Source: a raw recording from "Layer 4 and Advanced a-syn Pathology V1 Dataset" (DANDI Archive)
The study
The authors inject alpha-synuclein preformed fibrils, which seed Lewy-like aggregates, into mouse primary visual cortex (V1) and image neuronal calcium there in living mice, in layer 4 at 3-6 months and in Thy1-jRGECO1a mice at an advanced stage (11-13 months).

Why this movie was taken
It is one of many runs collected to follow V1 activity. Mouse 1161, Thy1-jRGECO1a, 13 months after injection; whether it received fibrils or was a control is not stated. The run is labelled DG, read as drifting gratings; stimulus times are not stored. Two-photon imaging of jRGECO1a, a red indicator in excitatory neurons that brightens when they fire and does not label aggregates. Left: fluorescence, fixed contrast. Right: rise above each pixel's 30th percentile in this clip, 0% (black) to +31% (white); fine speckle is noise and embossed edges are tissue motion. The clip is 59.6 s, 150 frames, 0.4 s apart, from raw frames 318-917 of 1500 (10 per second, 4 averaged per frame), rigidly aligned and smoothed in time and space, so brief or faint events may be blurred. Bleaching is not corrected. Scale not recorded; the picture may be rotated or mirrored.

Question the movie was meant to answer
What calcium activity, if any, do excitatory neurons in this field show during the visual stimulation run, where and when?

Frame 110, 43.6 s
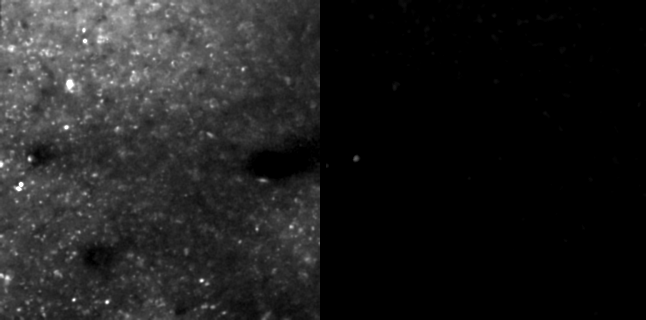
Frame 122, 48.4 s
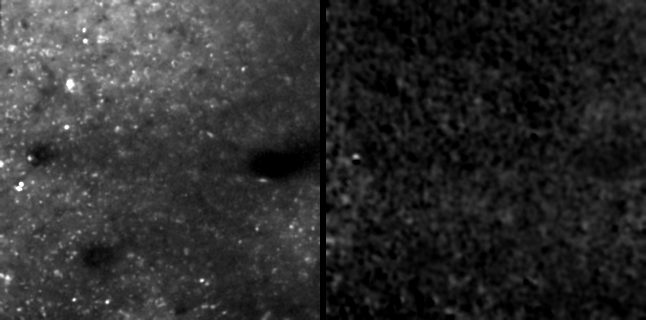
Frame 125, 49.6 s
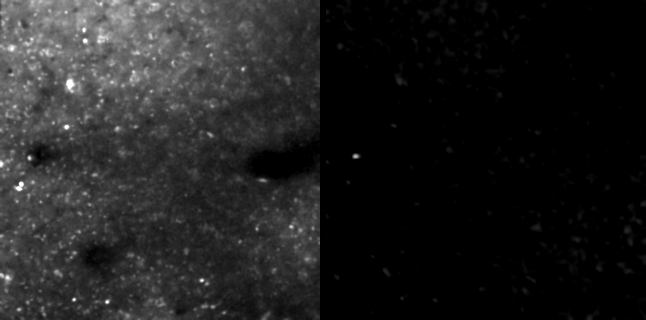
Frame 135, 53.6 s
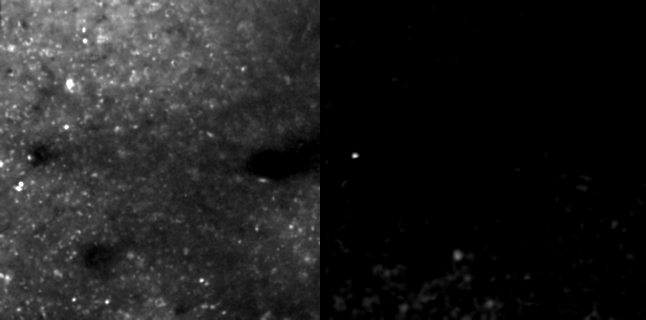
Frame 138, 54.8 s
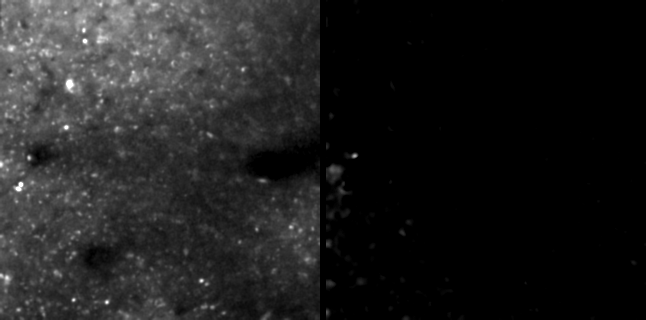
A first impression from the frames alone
The same three probable neurons are active together twice, in a different order. In the contact sheets the 'farther above' cell at 56.0-57.6 s lies where the cell between the left-hand gaps stood at 40.8-42.4 s, and the cell just above the lower-left gap also returns to the same place. With the mid-field-side cell (42.8 s, then 55.6-57.6 s), one trio was therefore active within about 2.5 s near 40.4-42.8 s and again near 54.4-57.6 s, both times continuing as the pool quieted. The first order was between-gaps, above-gap, mid-field side. In the second the above-gap cell was already faint at 54.4 s, and the other two were visible by 55.6 s. In other work V1 neurons reactivate in small co-active groups; that this is such an ensemble is a guess. A shared input or a tuning match to one repeated stimulus would also explain it. Each member also appears alone (28.8, 3.6-4.0 and 50.8 s), so the grouping is loose.

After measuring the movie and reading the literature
Three nearby cells brighten together once, not twice
Three small spots, probably neurons in a mouse's visual cortex, brighten at fixed places, but they do so truly together in only one of the two claimed episodes, both episodes fall when the tissue was moving, and the repeat is no more than chance once the choice of cells is counted.

The tests this claim needs either went against it or cannot be run. Co-activity over all 1500 raw frames, the same cells in another run, stimulus times, behaviour and focal depth are not available. Those that could be run are below.

Seen: three small spots around the lower-left gap brighten at fixed places. Their centres agree within about 1-1.5 px between episodes. Rises are 13-35% above surround, exceed nearly all sites of similar static brightness and survive subtraction of local in-plane blur. That they are neurons is an inference; the scale is unrecorded.

The three are jointly above threshold in 1 of 2 claimed episodes. Near 40-43 s, A (between gaps) and B (above gap) overlap, and C (mid-field side) rises only as they fall; near 55.6-57.6 s all three overlap. Temporal smoothing limits any statement about sub-second order.

The repeat is not beyond chance once the choice of cells counts. For this trio alone P runs from 0.02 to 0.32 with threshold, window and trace. Of 97 compact trios among 24 active sites, one repeats within +/-2 frames, and chance gives at least one with P 0.235. One looser count, over all trios at +/-3 frames, does exceed chance (23-28 vs 7-8).

Movement is the main confound. The clip's three lowest local registration values, measured without the spots, are frames 140, 141 and 106, inside the two episodes. Regressing out registration quality leaves one or no joint episode at every threshold; it could also remove real movement-linked activity. Correlations of 0.43-0.56 fall to 0.04-0.20 when the worst frames, including the core of the second episode, are dropped. Against a pure artefact: partial correlations remain 0.35-0.50 with motion and pool removed, the trio is silent in other bad frames, and peaks of B (3 of 6) and C (2 of 4) are not significantly tied to bad frames, though A's are (3 of 3, P 0.027).

Two other movies of this mouse show different fields. Repeated trios occur there, 4 and 1, but all five include the clip's worst-registered frame, so they share the confound.

No source paper was found. Recurring V1 ensembles tested with circular shifts are established (PMC8376248), and movement-linked correlation in fibril-seeded cortex is reported (PMC8643497). Nothing new is left. Verdict: real transients at three fixed spots, one joint event, ensemble reading not supported; shared movement or stimulus drive plus selection is the likeliest account, and its mechanism is untested.

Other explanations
1) Recurring ensemble: 1 of 2 epochs joint, different order, solo events, compact-trio P 0.235, repeat lost after motion regression. For: raw r 0.43-0.56, chosen-trio P as low as 0.02, and partial r as above. About 5-6%.
2) Motion artefact (axial shift or unmodelled blur) making much of the grouping: for, worst frames 106, 140, 141 and motion regression. Against, values exceed nearly all similar sites, survive in-plane blur subtraction, persist to 143-145 after partial recovery, and peaks of B and C are not significantly tied to bad frames (3 of 6, 2 of 4). z position cannot be measured. About 22%.
3) Tuning to a repeated stimulus as the sole cause: untestable, no stimulus times. About 8%.
4) Different structures: disfavoured, centroids agree within about 1-1.5 px.
5) Pool leakage: unlikely; surround subtracted, r with detrended pool 0.31/-0.05/0.09.
6) Alpha-synuclein effect: untestable, injection not stated.

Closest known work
Nearest, PMC8376248 (opened passages): V1 layer 2/3 ensembles in awake mice, spontaneous and evoked, defined against circular-shift surrogates, some recurring for weeks. Same: small co-active groups and the same kind of null. Differs: many neurons and repeated sessions; here three spots, one minute, no significant repeat. Nothing is left as new. PMC8643497 (opened passages): striatal PFF mice show raised pairwise correlation during whisking, not at rest, in S1; differs in area, known treatment and recorded behaviour. PMC7318612 (opened passages): axial motion during locomotion causes apparent changes in V1 boutons; same confound, but it says large structures are less affected. PMC5883328, PMC11575896 and PMC11291145: search openings only, not opened.

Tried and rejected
Rigid, tile-wise and blur-kernel corrections did not remove the transients, so in-plane motion as the whole cause is rejected. My first draft said B's four events lie near registration dips and that B is most exposed: withdrawn, since the count is 3 of 6 blur-corrected peaks (P 0.11) and A is the more tied (3 of 3, P 0.027). It also took repeated trios in the other movies as ordinary co-activity: withdrawn, since 5 of 5 include the worst-registered frame. Field matching in other movies failed. The clip is an excerpt, raw frames 318-917 of 1500, so event rates over the run are unknown. Averaging 4 frames and 1-2-1 smoothing spreads events over neighbouring 0.4 s frames: it blurs sub-second order and can widen overlap, but is unlikely to create the multi-frame overlap of epoch 2. The right panel's 30th-percentile baseline and display floor make the fading pool look black late in the clip; I measured the left panel (8-bit, gamma inverted). Saturation and z shift were not separately measured.

